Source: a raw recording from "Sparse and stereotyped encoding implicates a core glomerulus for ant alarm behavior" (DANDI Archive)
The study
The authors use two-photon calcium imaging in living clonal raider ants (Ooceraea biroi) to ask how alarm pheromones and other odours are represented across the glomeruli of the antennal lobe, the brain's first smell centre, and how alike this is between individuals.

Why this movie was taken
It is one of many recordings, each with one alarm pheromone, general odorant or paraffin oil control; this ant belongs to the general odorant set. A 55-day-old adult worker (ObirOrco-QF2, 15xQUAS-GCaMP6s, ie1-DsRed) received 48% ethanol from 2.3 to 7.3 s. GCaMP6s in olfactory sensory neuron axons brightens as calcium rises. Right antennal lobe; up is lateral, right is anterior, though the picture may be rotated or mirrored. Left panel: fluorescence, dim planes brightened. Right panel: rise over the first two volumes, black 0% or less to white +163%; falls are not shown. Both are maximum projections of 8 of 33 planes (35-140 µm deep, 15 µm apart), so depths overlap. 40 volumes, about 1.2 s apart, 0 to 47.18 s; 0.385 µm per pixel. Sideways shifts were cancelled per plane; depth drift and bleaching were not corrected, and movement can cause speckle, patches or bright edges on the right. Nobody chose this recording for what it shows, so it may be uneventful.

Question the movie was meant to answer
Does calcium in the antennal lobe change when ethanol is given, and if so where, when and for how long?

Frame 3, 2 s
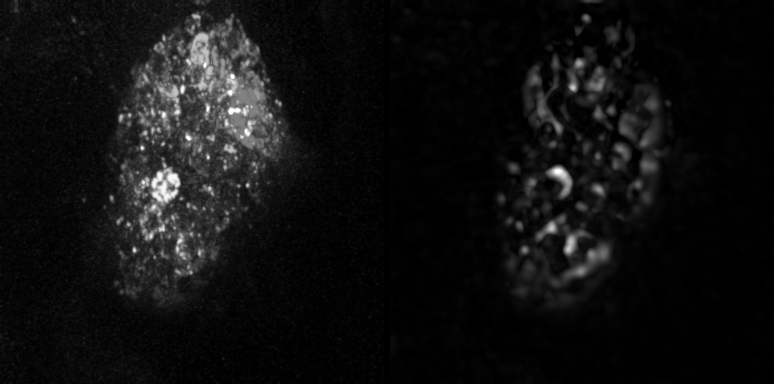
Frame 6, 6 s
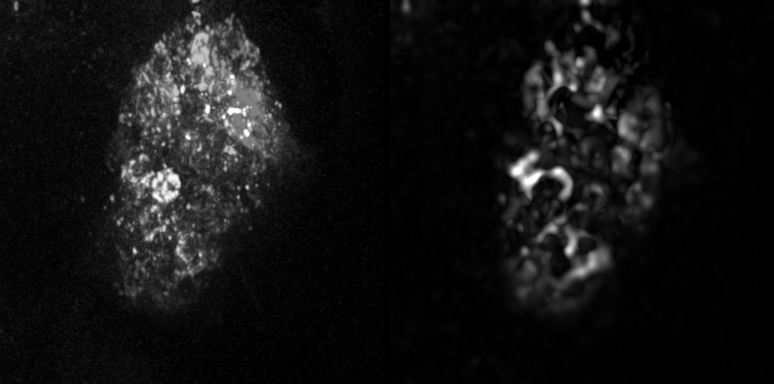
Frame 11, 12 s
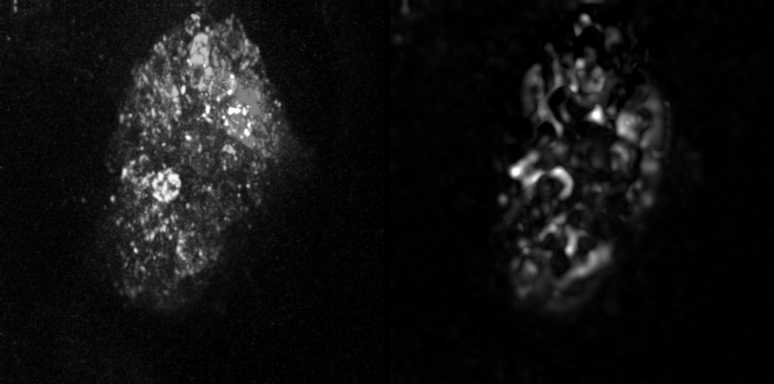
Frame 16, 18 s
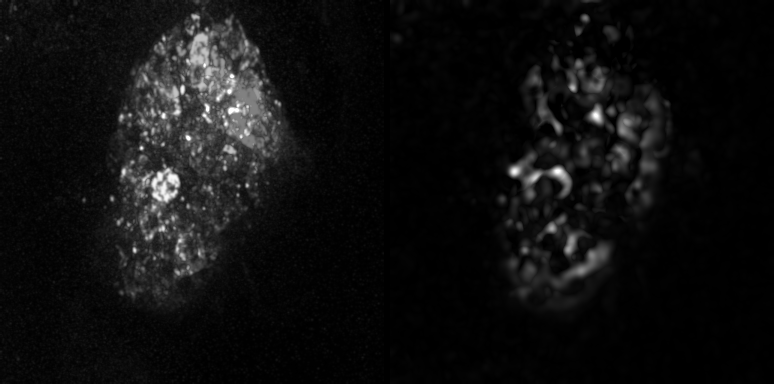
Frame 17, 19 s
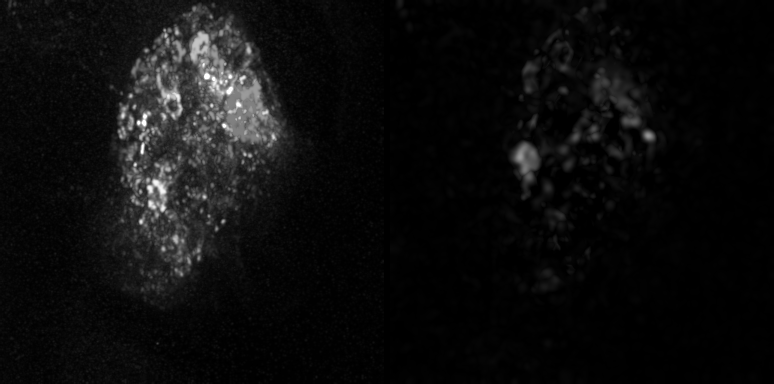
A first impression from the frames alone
Ethanol is followed by a strong, very local calcium rise in sensory terminals. Seen: a thick-rimmed patch appears at about 5 s, doubles by 6 to 8 s and fades after delivery ends at 7.3 s, while the adjacent rosette and its crescent barely change and the anatomy matches 2 to 4 s. Inference: only one or two of about 500 glomeruli receive strong input from concentrated ethanol, so a small general odorant is represented sparsely. It is the clearest event not explained by displacement. Weak point: my notes record that it did not recur in a second ethanol recording of this ant.

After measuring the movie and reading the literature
One-off glomerulus-sized calcium rise during ethanol
While an ant smelled ethanol, one small spot in its first smell centre brightened strongly for about 25 seconds in a way that brain movement does not explain, but the spot did not respond in a second ethanol recording of the same ant, so we cannot say that ethanol drives it.

Ants read odours through about 500 glomeruli. In this recording a spot about 13 um across, posterior and lateral to a bright rosette, brightens during a 5 s ethanol pulse. The first reader inferred that ethanol is represented by one or two glomeruli. The tests that claim needs most, a blank trial and all planes, were not available, and the one repeat came out against it.

The brightening itself is real (1 patch, 1 of 2 ethanol trials, 1 ant). It steps from 17% to 77% between 3.6 and 4.8 s and reaches 100% at 6 s. The raw left panel rises 1.8-fold, while the crescent and rosette beside it stay flat. Movement is the main worry: the lobe jumps between frames 2 and 3, so much of the right panel is displaced anatomy, made visible by a maximum projection and a two-volume baseline. The movie contains its own control. At 19.4 s the lobe snaps back to its original position (correlation 0.963 with frame 1); the crescent vanishes, yet the patch remains as one oval, up 62%, against 5-9% there in later frames. Its displaced centre reads only 34% then, so the peak size partly depends on position. Removing displacement leaves an 85% rise against residual noise of 2.5%, decaying with a time constant near 10 s.

The interpretation is weaker. The patch is the strongest of six areas that rise. In the second ethanol trial local landmarks match (correlation 0.906), but the site stays at 2-7%, and nothing within the surrounding window exceeds 24% in frames 3-9, versus 149% here. A weaker lateral ring rises in both ethanol trials, but also with ethylpyrazine. Odour-independent events may exist: in another ant a glomerulus-sized ring switches on about 33 s after the pulse, with no image jump. In favour of ethanol, the onset frame matches the ethylpyrazine response, and in three other ethanol movies local steps are about five times denser during the stimulus (8 in 15 frames against 9 in 90). That scan misses the ethylpyrazine onset, so it is only rough. I judge ethanol about 50%, coincidence 25%, another delivery effect 21%, artefact 4%.

The source paper was not open. The nearest paper I opened, PMC11265976, reports a countable set of ethanol-responsive glomeruli and accepts a region only if it responds in at least two trials. Under that rule this patch would not yet count. What is left as new is one well-verified but non-repeating event; its cause is untested. The remaining ethanol and paraffin oil trials, in all 33 planes, would decide it.

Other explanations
1. Spontaneous or otherwise odour-independent event coinciding with delivery, about 25%. For: no repeat; in another ant's ethanol movie (15999195) a glomerulus-sized ring switches on at frame 34 (39.9 s, about 33 s after odour end), up to +78% and raw 1.83x, with no image jump. Against: steps are about five times denser during the stimulus, and this patch has the largest step detected in the six movies (101%).
2. Delivery-linked but not ethanol, about 21%: air-pulse mechanics, arousal, movement (the lobe jumps at 2.4 s, at odour onset) or residue of an earlier odour. For: jump timing; no repeat. Against: the rise lags the jump by two volumes and is local. No blank trial tests it.
3. Displacement, projection or normalisation artefact, about 4%. The right panel takes the largest dF/F over planes against two volumes recorded before a jump, and this did produce the crescent and many edges. It could also inflate the amplitude. It does not explain a 1.8x raw rise without a new jump, or the patch at frame 17. Averaging is only two baseline volumes; all 40 volumes are shown, so excerpting in time is not involved, but plane selection is.
4. Second trial missed the glomerulus or it had adapted. This would rescue ethanol. Local landmarks match both the frame-1 position (0.906 with 15991473 frame 1) and the displaced position (0.89 with its frame 17), and the window maximum at that frame 17 is 39%, versus 118% in the main movie at a similar time (frame 18). A depth offset below the 15 um plane spacing, and adaptation, remain possible; trial order is unknown.

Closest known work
PMC11265976 (opened at passages) is the nearest: same species, GCaMP6s in sensory neurons, 48% ethanol among the odours. Same: ethanol activates a countable number of glomeruli, with no age effect; general odorant responses are shown in its Figure S3, by its caption. Different: a responding region had to respond in at least two trials, and a few trials with motion artefacts were excluded; this patch appears in 1 of the 2 ethanol trials here. Left as new: only this one non-repeating event.
PMC10334690: source paper, tried, not open.
PMC13733831 (abstract only): spontaneous calcium transients in O. biroi sensory neurons, in pupae rather than adults.
PMC2841603 (opened at passages): antennal lobe imaging of 11 aliphatic odours in Camponotus fellah; no ethanol stimulus in the passages read.
PMC8691435 (search abstract only): clean-air pulses activate honeybee glomeruli; bears on rival 2.

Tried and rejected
Global image registration of the second trial was too blunt (medians close to the best values); local registration replaced it, and it reverses my earlier view that the second trial's frame 17 cannot be compared with the displaced state. Matching the patch to other ants: rejected, no reliable landmarks. The step scan with dF/F alone finds the obvious ethylpyrazine response (134,252, frame 5, +91%). The stricter scan that also needs a 1.2x raw rise finds the patch but MISSES that ethylpyrazine onset, because bright overlapping planes dilute it; its counts are lower bounds, and it also picks up some displacement edges such as (171,169), the crescent. The late step at (97,224) in 15991473 has only a 1.2x raw rise and is not relied on.

